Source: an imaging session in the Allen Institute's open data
# VIP interneurons tell new pictures from old, one picture at a time

A mouse that had been trained on one set of eight photographs was shown a different set for the first time. Six of the pictures were new to it. Two were carried over from training. Through the first three pictures, all new, the VIP interneurons of its visual cortex were intensely active. Then, 45 seconds in, a familiar picture came up, and within a few seconds the population went quiet in four cortical areas. Nine seconds later a new picture returned, and so did the activity.

VIP cells are already known to be more active on days with new pictures than on days with familiar ones. A comparison between days leaves open whether novelty puts the cortex into a lasting state or is judged for each thing the animal sees. In this mouse the cells switched picture by picture. The session also caught novelty wearing off: the response halved within eight minutes, or about 20 seconds of viewing per picture.

## The cells and the experiment

VIP cells, named for the vasoactive intestinal peptide they make, are inhibitory neurons concentrated in the upper layers of cortex. Other work has shown that they inhibit somatostatin interneurons, which inhibit them in return and also inhibit excitatory cells. Active VIP cells can therefore release the local circuit from inhibition. They are recruited by running, and in primary visual cortex they favour weak stimuli over strong ones (Millman et al., 2020, eLife). Garrett et al. (2020, eLife) found that new pictures drive them, whereas familiar pictures suppress them and leave them ramping up between presentations.

Here, two-photon imaging followed the calcium indicator GCaMP6f about 11 times a second in an adult female mouse. The account rests on 65 cell bodies: 20 in primary visual cortex (V1), and 21, 8 and 16 in the lateral (LM), anterolateral (AL) and anteromedial (AM) visual areas. They lay near 175 µm deep or, except in LM, near 270 µm. Another 22 signals that looked like dendrites or axons were left out, as was one that appeared to be a cell showing through from the other depth.

A picture flashed for a quarter of a second every 0.75 s, and the mouse earned water by licking promptly when the picture changed. Each unbroken run of one picture, called an encounter below, lasted about ten seconds. Each picture had 35 to 38 encounters in the hour. About 4% of flashes were omitted. Five minutes of grey screen came before and after the task, and a 30-second film played ten times at the end. The mouse ran through 93% of the task, typically at 25 cm/s. It caught 72% of changes in the first 35 minutes and only 13% in the last 20.

Activity is given as percent change from a cell's median fluorescence (ΔF/F). A "flash response" is the rise from the onset of a flash to 0.15–0.45 s later. Unless a change is specified, it refers to the fourth and later flashes of an encounter.

## New pictures excite most cells and familiar ones suppress a third

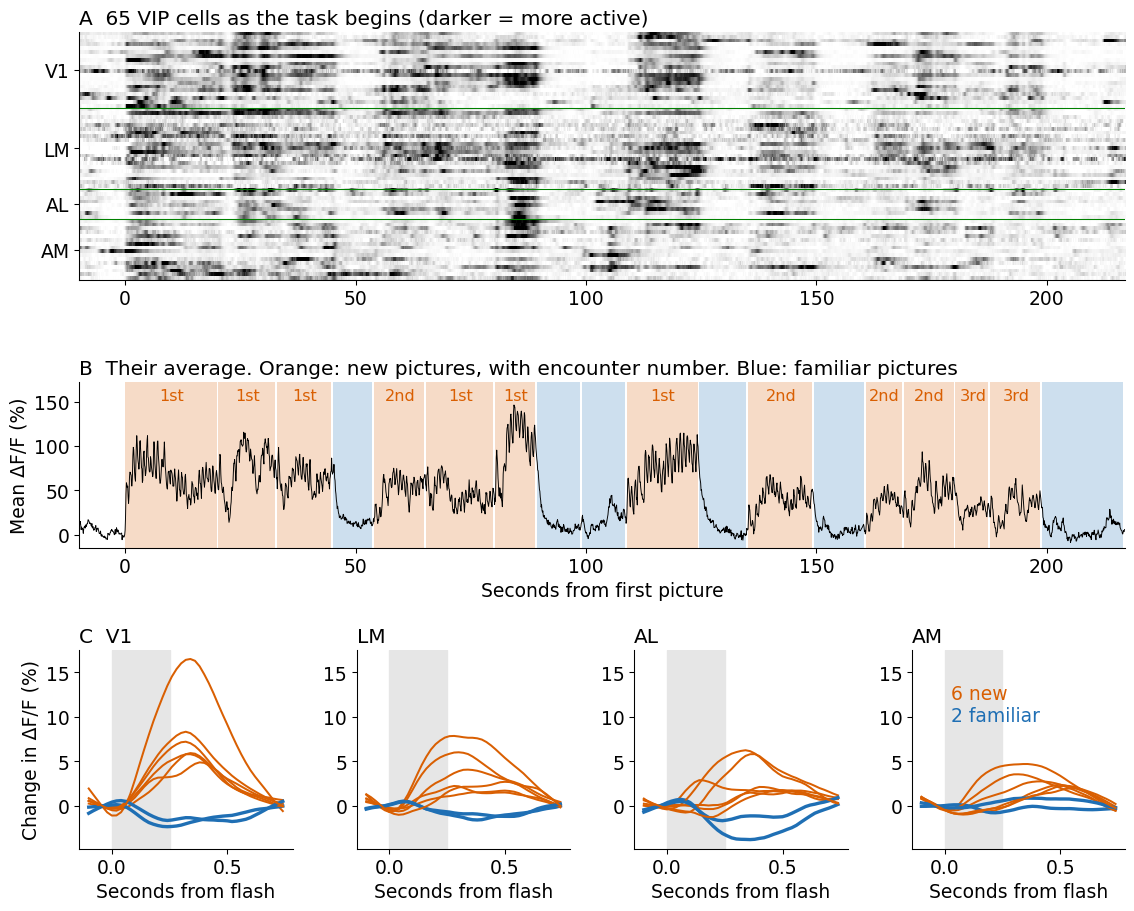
In the first five minutes, the average flash response was +12% for new pictures and −1% for the familiar pictures interleaved with them. Over the whole hour, all six new pictures gave positive responses, from 1.9% to 7.3%, and both familiar pictures gave negative ones, −0.7% and −1.4%. Of the 65 cells, 47 responded significantly more to new pictures than to familiar ones, and none did the reverse. Familiar flashes reliably lowered fluorescence in 23 cells and raised it in five.

The preference appeared in 17 of 20 cells in V1, 14 of 21 in LM, 6 of 8 in AL and 10 of 16 in AM, and at both depths. Over the first three encounters, new pictures evoked 24% in V1 and only 5–8% in the higher areas. V1 owed its lead to its 14 shallower cells, at about 30%. Its six deeper cells gave 9%, much like the other areas. In V1, LM and AL the two kinds of picture drove opposite rhythms: fluorescence peaked about a third of a second after a new picture appeared, close to when it reached its trough after a familiar one. AM responded about 0.1 s later than V1 and showed little suppression.

The mouse noticed the difference too. Early on, it slowed by about 5 cm/s at each flash of a new picture, against 1 cm/s for a familiar one. But movement does not explain the neural contrast. During steady running without licking in the first ten minutes, responses were still +7.8% and −0.6%. Average pupil size was the same for the two kinds of picture, and the response in cell bodies was four times that in the surrounding tissue.

The main weakness is that there were only two familiar pictures, which might simply be poor stimuli. Two pictures picked at random would be the weakest of eight once in 28 tries. The best evidence for familiarity is that the new pictures came to resemble them.

A likely mechanism is a shift in the contest between VIP and somatostatin cells. Somatostatin cells in layer 4 of V1 respond more to a stimulus as it becomes familiar over days (Hayden et al., 2021, Journal of Neuroscience). If their counterparts in the upper layers do the same, a familiar picture would actively inhibit VIP cells, giving the negative response seen here. No somatostatin cells were recorded, so this remains a hypothesis.

## Half of the novelty response is gone in five encounters

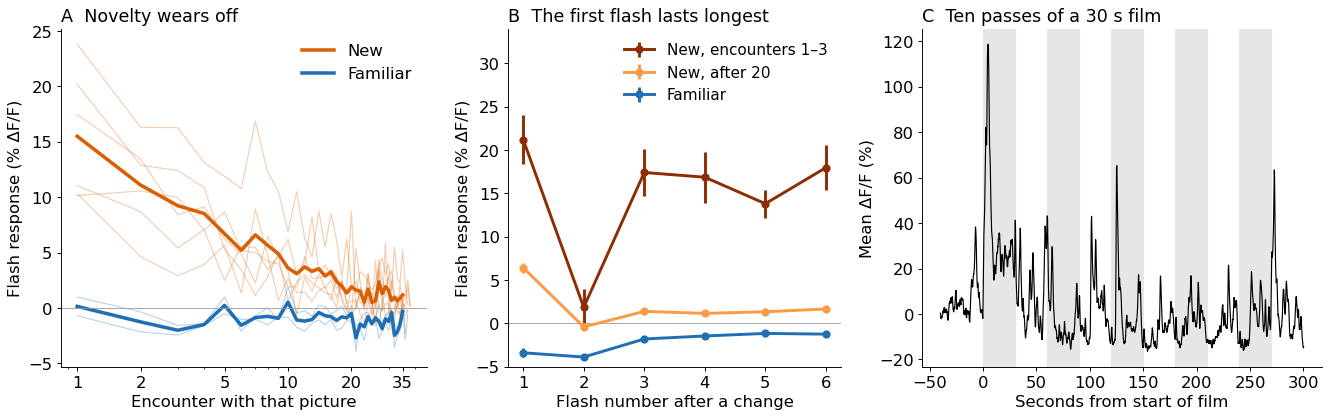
The flash response to a new picture averaged 15.5% on its first encounter, 11% on its second and 6.7% on its fifth. The fifth came about eight minutes into the task, when the picture had been flashed some 80 times. After the twentieth encounter the response averaged about 1%. All six pictures followed this course, and 59 of the 65 cells declined. The loss carried over between encounters, although these were typically 80 seconds apart with other pictures in between.

Familiar pictures stayed near −1% throughout. An hour was not enough to close the gap: in the last 20 minutes, new pictures still gave +1.0% against −1.3%, and held mean activity about 11 percentage points higher. Most of the excitation was lost in minutes, whereas gaining the suppression seems to take longer.

Resting fluorescence fell by only 5% on average, but 25 cells dimmed or brightened by more than a fifth, probably because the focus drifted. This does not explain the decline: in the 24 steadiest cells the response still fell from 14% to 1%. Nor does loss of interest in the task, because most of the response had gone while the mouse was still performing well. The pupil widened by a fifth over the hour, and allowing for pupil, running, licking and brain motion left the decline intact.

Does each picture have its own clock? The last two new pictures to appear, at 80 and 109 seconds, evoked the two largest first-encounter responses, but one of them was the strongest stimulus all hour. Encounters and elapsed time advanced together, and they predicted held-out responses about equally well (79% and 78% of the variance). A general fading of novelty cannot be excluded. The natural guess is that synapses activated by each picture weaken with use, either on the VIP cells or upstream, and that a slower process later adds inhibition.

## The cells signal a change mainly when it brings something new

The task rewarded every change of picture equally, but the VIP cells did not treat changes equally. A switch from a familiar picture to a new one evoked +10.8%, and a switch between new pictures +8.2%. The ten switches between the two familiar pictures gave only +1.3%, though this was reliably more than a familiar repeat. A switch from new to familiar gave −4.2%, part of which is the fading of earlier activity.

The mouse caught 27 changes to a familiar picture, and on these the average response was negative. For changes to new pictures, hits and misses did not differ detectably once picture and exposure were allowed for (0.8 ± 0.9 percentage points). A population burst of VIP activity was thus neither necessary nor sufficient for a lick. While engaged, the mouse did catch more changes to new pictures than to familiar ones, 76% against 58%, but the shortfall came from just one of the two familiar pictures. Of its 26 misses of new pictures in that period, 22 were licks that came just too late.

The response to the first flash after a change outlasted the rest. From the first three encounters to those after the twentieth, it fell from 21% to 6.4%, while the response to repeats fell from 12% to 1%. It survived on late missed trials when the mouse ran straight on. Cells that began by responding to nearly every flash of a new picture ended up marking its arrival and then holding a low, steady level. This is what one would expect if an input that adapts within a second or two sat on top of a slowly weakening drive, so that eventually only the unadapted first flash stood out.

## Stopping to lick interrupts the novelty signal

When the mouse caught a change to a new picture, it slowed from 26 to 5 cm/s to drink. The picture went on flashing, yet mean activity one to two seconds after the change was only 4%, down from 8% before it (leaving aside the first five minutes). It climbed to 15% by four to five seconds, once running had resumed. Against that later level the dip was significant in 45 cells. Only three cells did the opposite, all in AM, and the strongest of them also became active when the mouse stopped without licking.

Missed changes through which the mouse kept running showed no such lasting dip, although most came late, when activity was low anyway. Stopping may also explain the near absence of a response to the second flash in early encounters, seen in the figure above: the mouse all but halted at every one of those changes. Decay of the first flash's calcium signal contributes too.

Reward activates most VIP cells across the cortex in mice first learning an auditory task (Szadai et al., 2022, eLife). In this trained, running mouse the net effect of collecting a reward was the reverse. Water was not needed: activity was also held down on 21 misses when the mouse stopped but earned nothing. Probably the loss of running-related drive outweighed any reward signal, although licking and a small shift of the brain accompanied these stops.

## In an omitted flash, some cells climb to their grey-screen level

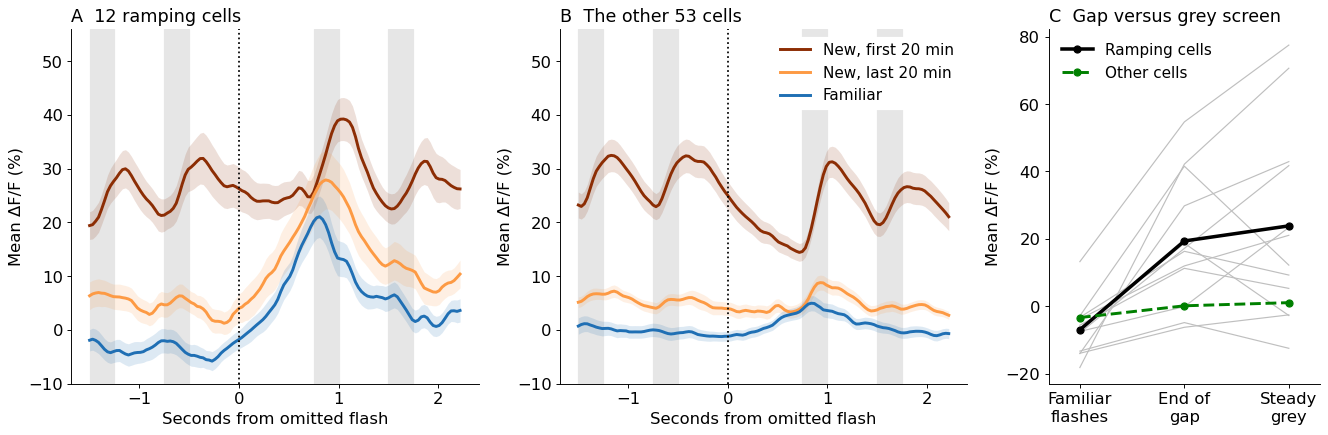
When a flash was omitted, 12 of the 65 cells ramped up significantly through the gap. Eight were in V1, three in AL, one in LM and none in AM. Counting only omissions of familiar pictures raised the number to 16, including two in AM. The ramping cells were not a separate class from the novelty cells. Their early response to new pictures was 13%, against 12% for the rest.

At first sight the ramp seems to be learned within the hour. On trials not used to pick the cells, fluorescence rose by about 18% when a familiar picture was omitted. For new pictures it rose by less than 1% in the first 20 minutes and by 16% in the last 20. It is tempting to conclude that the cells came to expect the new pictures and then signalled their absence.

Three observations argue against this. First, what changed was mostly the starting point. The cells ended the gap at a similar level after new and familiar pictures, 22% and 17%, and their inferred firing during the gap did not differ detectably, even in the first 20 minutes. Early on, the decaying response to the previous flash hid the ramp. Second, with familiar pictures the rise began about 0.3 s before the missing flash was due. It began in ordinary intervals too, where the next flash cut it short.

Third, the cells were also active when no flash was due at all. In the second half of the task they sat at −7% during familiar flashes and reached 19% by the end of a gap. On the steady grey screen after the task, with the mouse still running, they averaged 24%. All 12 were more active on grey than during familiar flashes. The other cells moved only from −3% to 1%.

The simplest reading is that these cells are spontaneously active when a running mouse faces a blank screen. Each familiar flash pushes them down, and an omission gives them time to recover. This agrees with electrical recordings in the same task, in which visual cortical firing ramped through omissions without a break at the expected time (Nitzan and Buzsáki, 2025, Science Advances). However, fluorescence was still climbing when the gap ended, and inferred firing, a measure that favours bursts, was about twice as high in the gap as on steady grey. Either a rebound from inhibition or expectation could supply such an excess.

## A film revives the population for one pass

After the hour of habituation and five minutes of grey, the film drove mean activity to a peak of 125% within five seconds. Activity averaged 38% over the first pass, 8% over the second and −2% over the remaining eight. For 46 of the 65 cells the first pass was the strongest of the ten. The cells had therefore kept their capacity to respond.

Running speed was about 30 cm/s both before and during the first pass, and the pupil narrowed. The mouse often rested during later passes, but even while it ran, activity averaged only 3%.

This result complicates a pure novelty account. The film is a standard ending to these sessions, and the mouse had probably seen it on earlier days. Activity was also high in the first ten seconds of the recording (81%), before any picture. It rose again to 29% some 10–25 seconds after the flashes ended, although the mouse resumed running at that moment. Each of these events happened only once. They suggest that an abrupt change of situation also recruits VIP cells, with an effect that fades in tens of seconds.

## The cells carry picture identity and share fluctuations within an area

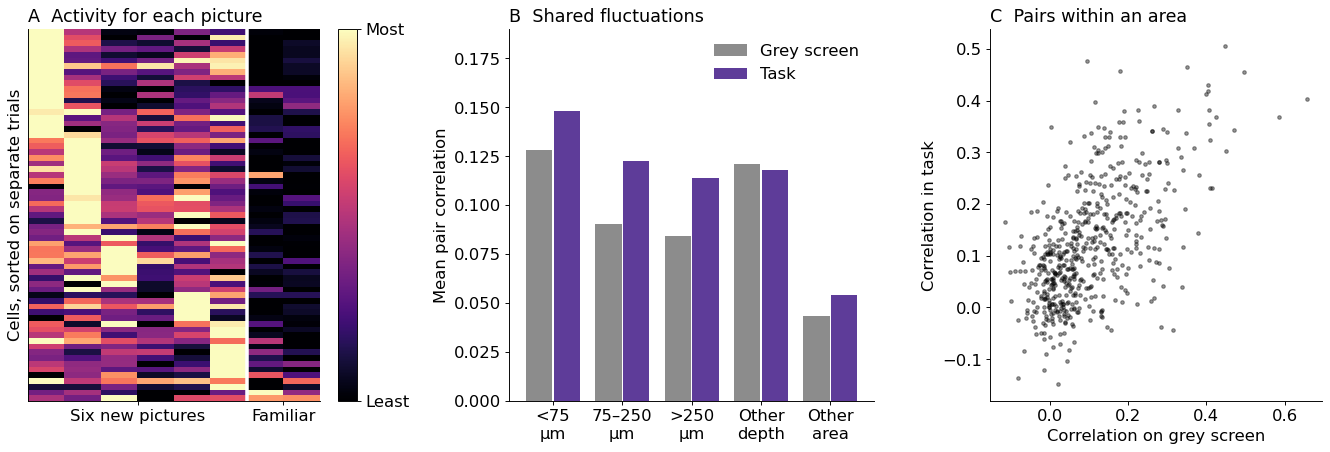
A broadcast alarm would drive the same cells for every new picture. Instead, 61 of the 65 cells distinguished among the six, and five of the six pictures were the favourite of at least five cells. On held-out encounters, the average cell's best new picture raised its activity 35 percentage points above the familiar level, and its worst by 5. From the cells' activity levels during one flash, which include calcium left by earlier flashes, the new picture could be identified 90% of the time, where chance is 17%. The flash response alone gave 55%, and running, pupil and eye position together only 18%. Activity levels still gave 84% in the last 20 minutes. They also distinguished the two familiar pictures (81%; chance 50%).

The cells also fluctuated together without any stimulus. On the grey screen, after allowing for running, pupil and brain motion, the mean correlation was 0.09 for pairs in the same imaging plane and 0.12 for pairs at different depths in one area. For pairs in different areas it was 0.04. The excess came mostly from V1, where pairs averaged 0.20, against 0.06–0.10 in the other areas. Within a plane, correlation fell from 0.13 at separations under 75 µm to 0.08 beyond 250 µm, a trend that was not reliable. Neighbours in a plane were no more alike in picture preference than distant cells.

Pairs that fluctuated together on grey also did so from flash to flash in the task. Across 548 pairs within areas, the two measures correlated at 0.60, against 0.13 with cell identities shuffled. Coupling on grey said little about shared picture preference (0.17, against 0.10 shuffled).

A plausible arrangement is that each VIP cell receives two kinds of input. One is shared within an area, most clearly in V1, and is present with or without pictures. The other is visual and differs from cell to cell. If so, a new picture would release inhibition through its own particular set of VIP cells, most strongly during its first few dozen flashes. That would be a useful moment for cortex to learn the picture. Whether excitatory cells really are released, and whether this helps to store anything, cannot be told from VIP cells in one mouse.

